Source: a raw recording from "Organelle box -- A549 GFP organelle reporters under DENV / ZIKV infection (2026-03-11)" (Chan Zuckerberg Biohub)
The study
Live A549 human lung adenocarcinoma cells, each well carrying one GFP-tagged organelle marker, were imaged in 3D every 6 h on a spinning-disk confocal, in two uninfected replicate wells, a dengue-infected well and a Zika-infected well per marker.

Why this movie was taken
It is one of 9 fields of dengue well C6 with GFP-tagged GOLGA2, a marker for the Golgi apparatus, collected to compare organelles with and without virus; it was not chosen for what it shows. Left: GFP, the archive's maximum projection, which may not span the cells' whole depth; gamma 0.7, fixed contrast, brightest parts can saturate. Right: one plane of label-free phase, computed from brightfield. 0.353 µm per pixel. Four frames, at 0, 6, 12 and 18 h after the first; filming began a few hours after virus was added, exact delay and dose not given. No channel reports which cells are infected. Cells can move, divide or detach unseen between frames. Bleaching, drift and focus are uncorrected. Fields of one well are not independent replicates and may overlap.

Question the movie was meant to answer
Do the GOLGA2 signal and the cells' appearance in phase change over 18 h in a dengue-exposed well, and does any change differ from that in uninfected wells?

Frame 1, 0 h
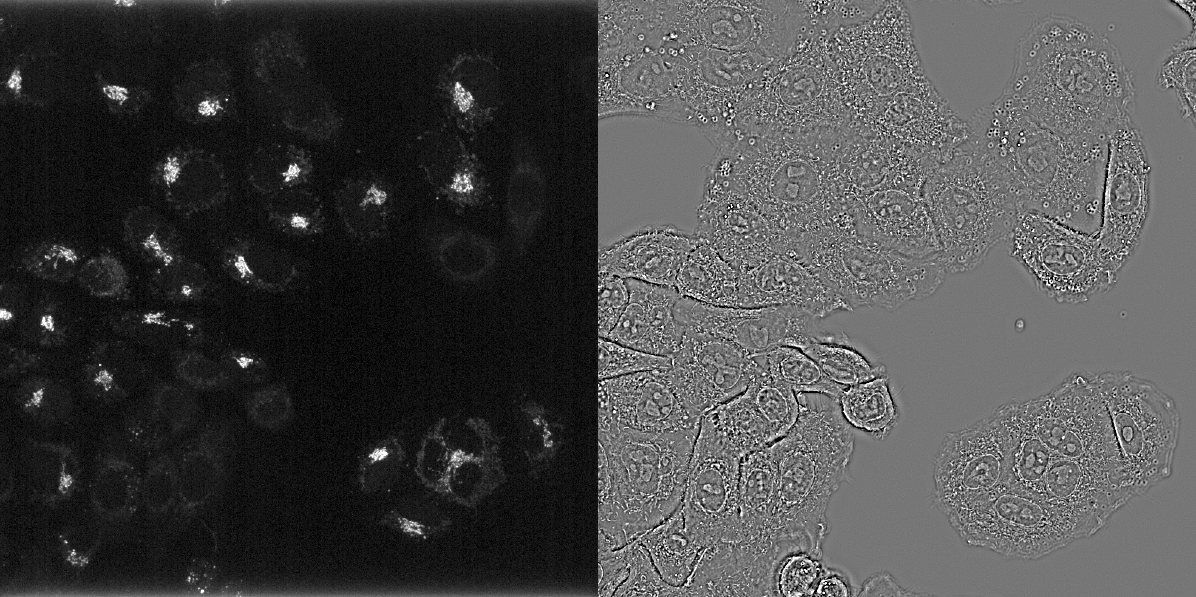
These A549 cells are spread as epithelial islands, and most hold their Golgi as one compact body against the nucleus, the usual interphase arrangement. GOLGA2 (GM130) is a cis-Golgi matrix protein that helps tether vesicles arriving from the ER and link stacks into a ribbon, which dynein draws along microtubules toward the centrosome. The tag therefore reports where cis-Golgi membrane sits and how connected it is, not secretion itself.

Dengue depends on this pathway: in other work it replicates on remodelled ER, buds into the ER lumen, and matures through the Golgi, where glycans are trimmed and furin cleaves prM. The experiment asks whether that traffic, or the cell's stress response, alters the Golgi.

A few hours after virus addition, the ribbons are knotted clusters beside dark nuclei, with fine puncta around some. Variation already exists: one Golgi is drawn out into a string, and in the lower island one is shared among three close-set nuclei, probably in a single multinucleate cell. Several cells show only a dim perinuclear haze, probably from low tag expression or a Golgi outside the projected depth. In phase, nuclei and nucleoli look intact and most cells are flat. In a rounded pair at the lower edge, the better-seen cell has GOLGA2 in scattered puncta, as in mitosis, so the pair is more likely dividing than dying. Nothing here identifies infected cells.

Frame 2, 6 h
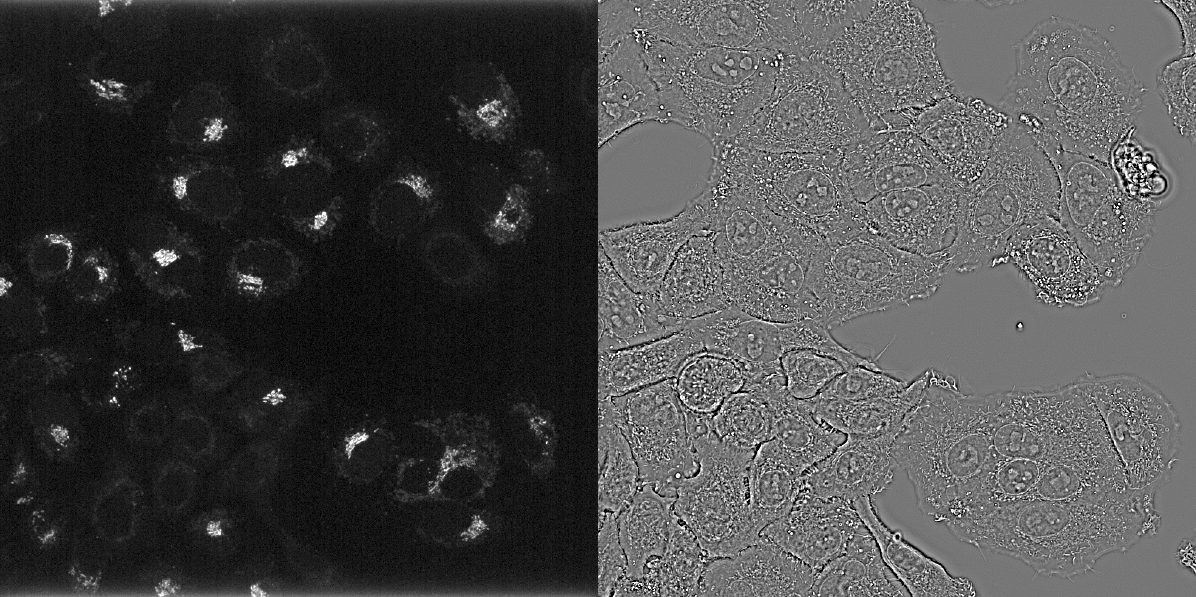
Most cells keep a connected, juxtanuclear Golgi, so six more hours with virus have not dispersed the cis-Golgi across this field. GOLGA2 still marks dense clusters, but several have been remodelled: one cell's Golgi now curves along its nucleus, another's lies in parallel strips, and the Golgi shared by the three nuclei in the lower island has lengthened from about 15 to 19 µm. Cell movement and ribbon turnover can reshape a Golgi this much without infection.

The clearest fragmentation is in one rounded cell of the crowded island, whose Golgi is now separate puncta. It is probably entering mitosis: in other work, CDK1 phosphorylates GM130, which then binds importin-α instead of the tether p115, and the ribbon disassembles (PMC6754406). Stress remains possible.

At the upper island's margin, a shrunken, blebbed body, probably an apoptotic cell, lies near where a slender, dimly tagged cell was. Near the island's top edge, another dimly tagged cell has drawn in its margins and left retraction fibres; it may be rounding up, moving or in early distress. One probable death cannot be attributed to dengue. The earlier rounded pair is gone, having respread or detached unseen.

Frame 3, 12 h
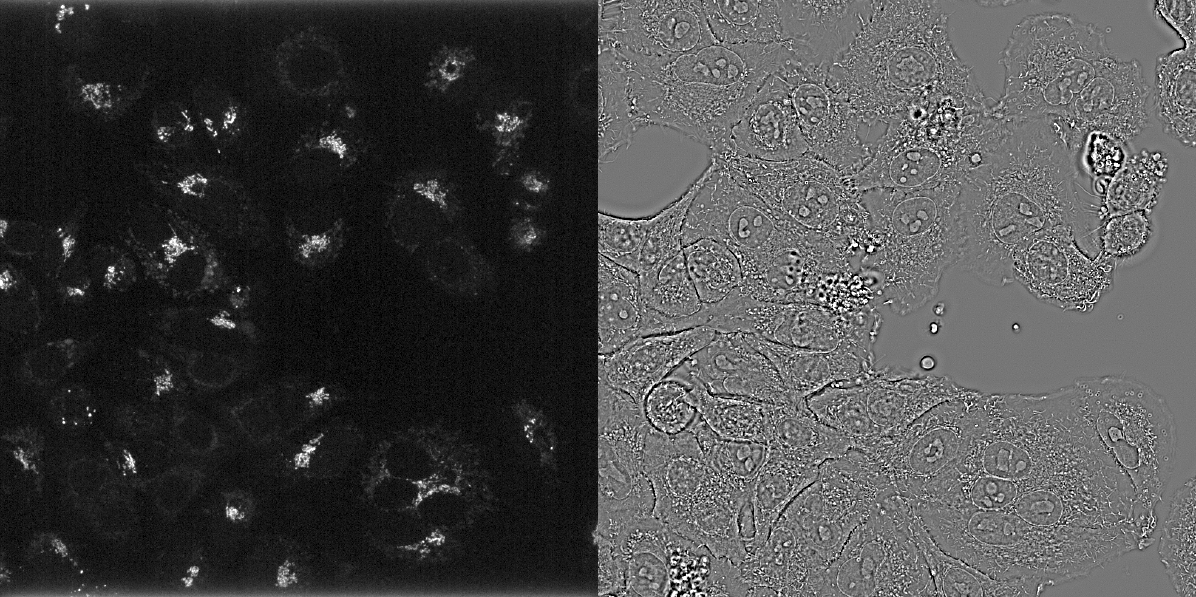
Most cells still keep a juxtanuclear cis-Golgi at 12 h, while death and probable division are changing who is in the field. Several ribbons look looser, and the Golgi of the multinucleate-looking cell in the lower island has thinned into strands within a fainter scatter, without growing longer; this is not a shared collapse.

Dying cells are now more evident: vacuolated, granular bodies lie at about four sites among flat neighbours. Two carry small clumps of GOLGA2, probably remnants of tagged cells. One stands where the cell with the strip-like Golgi was, the other near the cell that had drawn in its margins, so both may have died in this interval. Dengue, stress or crowding could cause this.

Near the top, two close-set nuclei with scattered Golgi pieces occupy roughly where one cell was, perhaps daughters reassembling their ribbons. Two nuclei likewise replace one at the top of the upper-right group, each with its own Golgi. Two small rounded cells at that group's margin, each with a Golgi, may be daughters of the spread cell that was there.

A rounded cell with few puncta remains in the crowded island. It is about 17 µm across, against about 22 µm for the rounded cell at 6 h, and a flat cell with a gathered Golgi lies beside it. It may therefore be a different cell in ordinary mitosis, so arrest is not shown.

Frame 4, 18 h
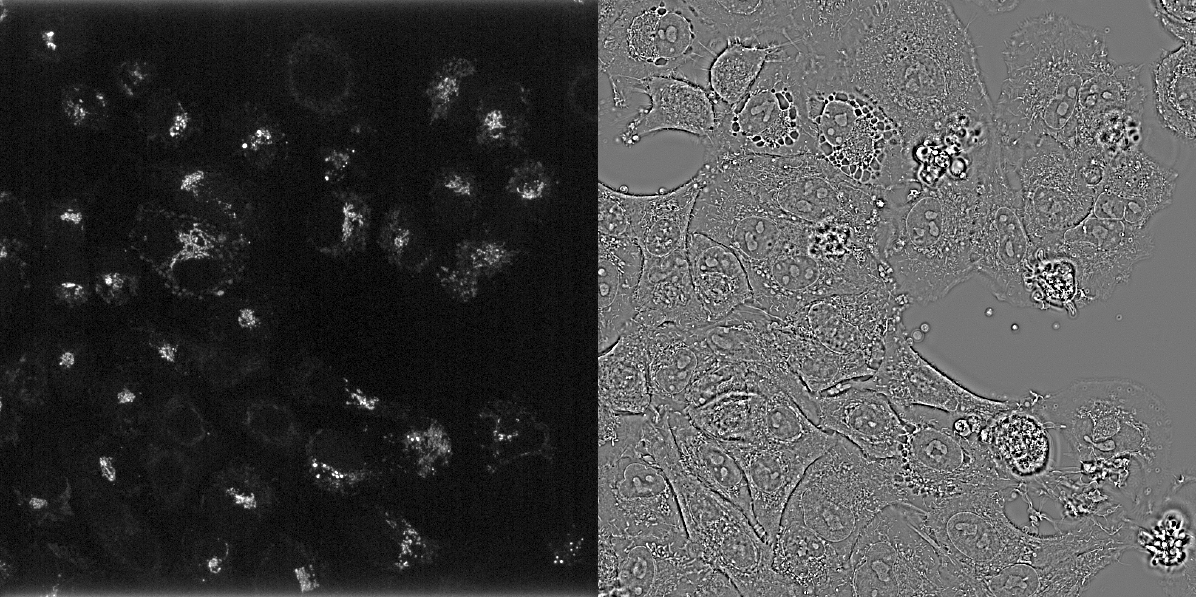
Cell damage is now plain in several places, yet most cells still hold a gathered cis-Golgi. The lower island's multinucleate-looking cell has lost its spread form; a rounded, granular body lies at about its place, its GOLGA2 strands replaced by diffuse fragments. It has probably collapsed and is dying; in other systems caspases cleave several golgins (PMC4635215). Two more granular bodies, carrying separate GOLGA2 dots, stand where flat cells lay at 12 h.

New vacuoles, mostly 2 to 4 µm across, ring the nucleus and juxtanuclear cytoplasm of three upper cells, two roughly where the possible daughters were; a lower cell has a finer ring. Two of these four show GOLGA2 as separate globules, while the others keep a compact Golgi, so vacuolation does not require dispersal. The vacuoles lack GOLGA2, which argues against swollen cis-Golgi. They could be swollen ER or endolysosomes: Zika causes ER-derived vacuolation in other work (PMC6971992), but stress can too.

Golgi opening also reaches flat cells. In the upper island, a Golgi between two close-set nuclei has spread into a network with globules around one nucleus.

The right-margin rounded cells appear to have respread, consistent with daughters. The crowded island's rounded cell is gone, but two compact Golgi bodies now lie near its place, so it may have divided.

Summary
GOLGA2 helps tether incoming vesicles and link Golgi stacks, and motors gather the ribbon beside the nucleus. Dengue particles mature along this route in other work. At 0 h, most A549 cells with a clear signal held a compact juxtanuclear cis-Golgi. By 6 h, most remained gathered, although several had changed shape; one rounded cell had separate puncta, and one shrunken, blebbed body was probably apoptotic. At 12 h, several ribbons were looser, granular dying bodies lay at about four sites, two with GOLGA2 remnants, and paired cells suggested division. By 18 h, the multinucleate-looking cell of the lower island had apparently collapsed, its Golgi strands replaced by diffuse fragments; other granular bodies replaced flat cells, and four cells had rings of vacuoles lacking GOLGA2. Many neighbours stayed flat, with a gathered Golgi. The Golgi therefore loosened unevenly, cell by cell, against a background of migration, probable division and death. Dengue, stress, crowding and light exposure all remain possible causes.

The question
Yes within this field, and the comparison favours a difference from uninfected wells without proving its cause. Golgi bodies become gradually less compact: their median solidity (filled fraction of the outline) falls from about 0.8 at 0 h to 0.7 at 18 h. It ends at 0.80 to 0.84 in three uninfected fields from two wells, where it does not fall, and at about 0.6 in a second field of the dengue well. Phase shows one clear dying body at 6 h, about four at 12 h, and six or more with vacuolated cells at 18 h. The uninfected fields show almost no such bodies and no rings of large vacuoles, although rounded cells with scattered GOLGA2, probably mitotic, occur there too. The second dengue field has a few dying bodies but no comparable vacuole rings, and one Zika field also shows dying bodies, so these need not be dengue-specific. Infected cells are unmarked, and with one dengue well a well effect cannot be excluded. Overall brightness cannot be compared safely. In other cell types, dengue made GM130 staining expand and disperse by 48 h (PMC8648732), which fits the direction seen here.

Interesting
1. At 18 h, vacuoles ring four nuclei, but only two of these cells show globular GOLGA2, and the vacuoles themselves lack it. Vacuolation may begin independently of the Golgi, perhaps from swollen ER or endolysosomes. The mismatch is clear; its cause is uncertain. Image ER and lysosome markers every few minutes, then stain for dengue NS3 or dsRNA.

2. In the outermost cell of the lower island, a granular mass indents the nucleus at 12 h, with GOLGA2 along its edge; by 18 h the nucleus is pinched and the Golgi is a few dots. Dengue gathers ER into perinuclear replication compartments in other work (PMC10754076), which could crowd both organelles, but indented nuclei also occur in an uninfected field. Confidence is low. Combine an ER marker with dsRNA staining and compare nuclear shape with and without virus.

3. At the upper-right island's edge, a cell showing only haze at 0 h appears to be a rounded, granular body at 18 h, with a stronger, diffuse signal. Rounding could concentrate the tag, or dying material could autofluoresce; identity across the gaps is probable only. Image untagged dying cells and stain endogenous GOLGA2.

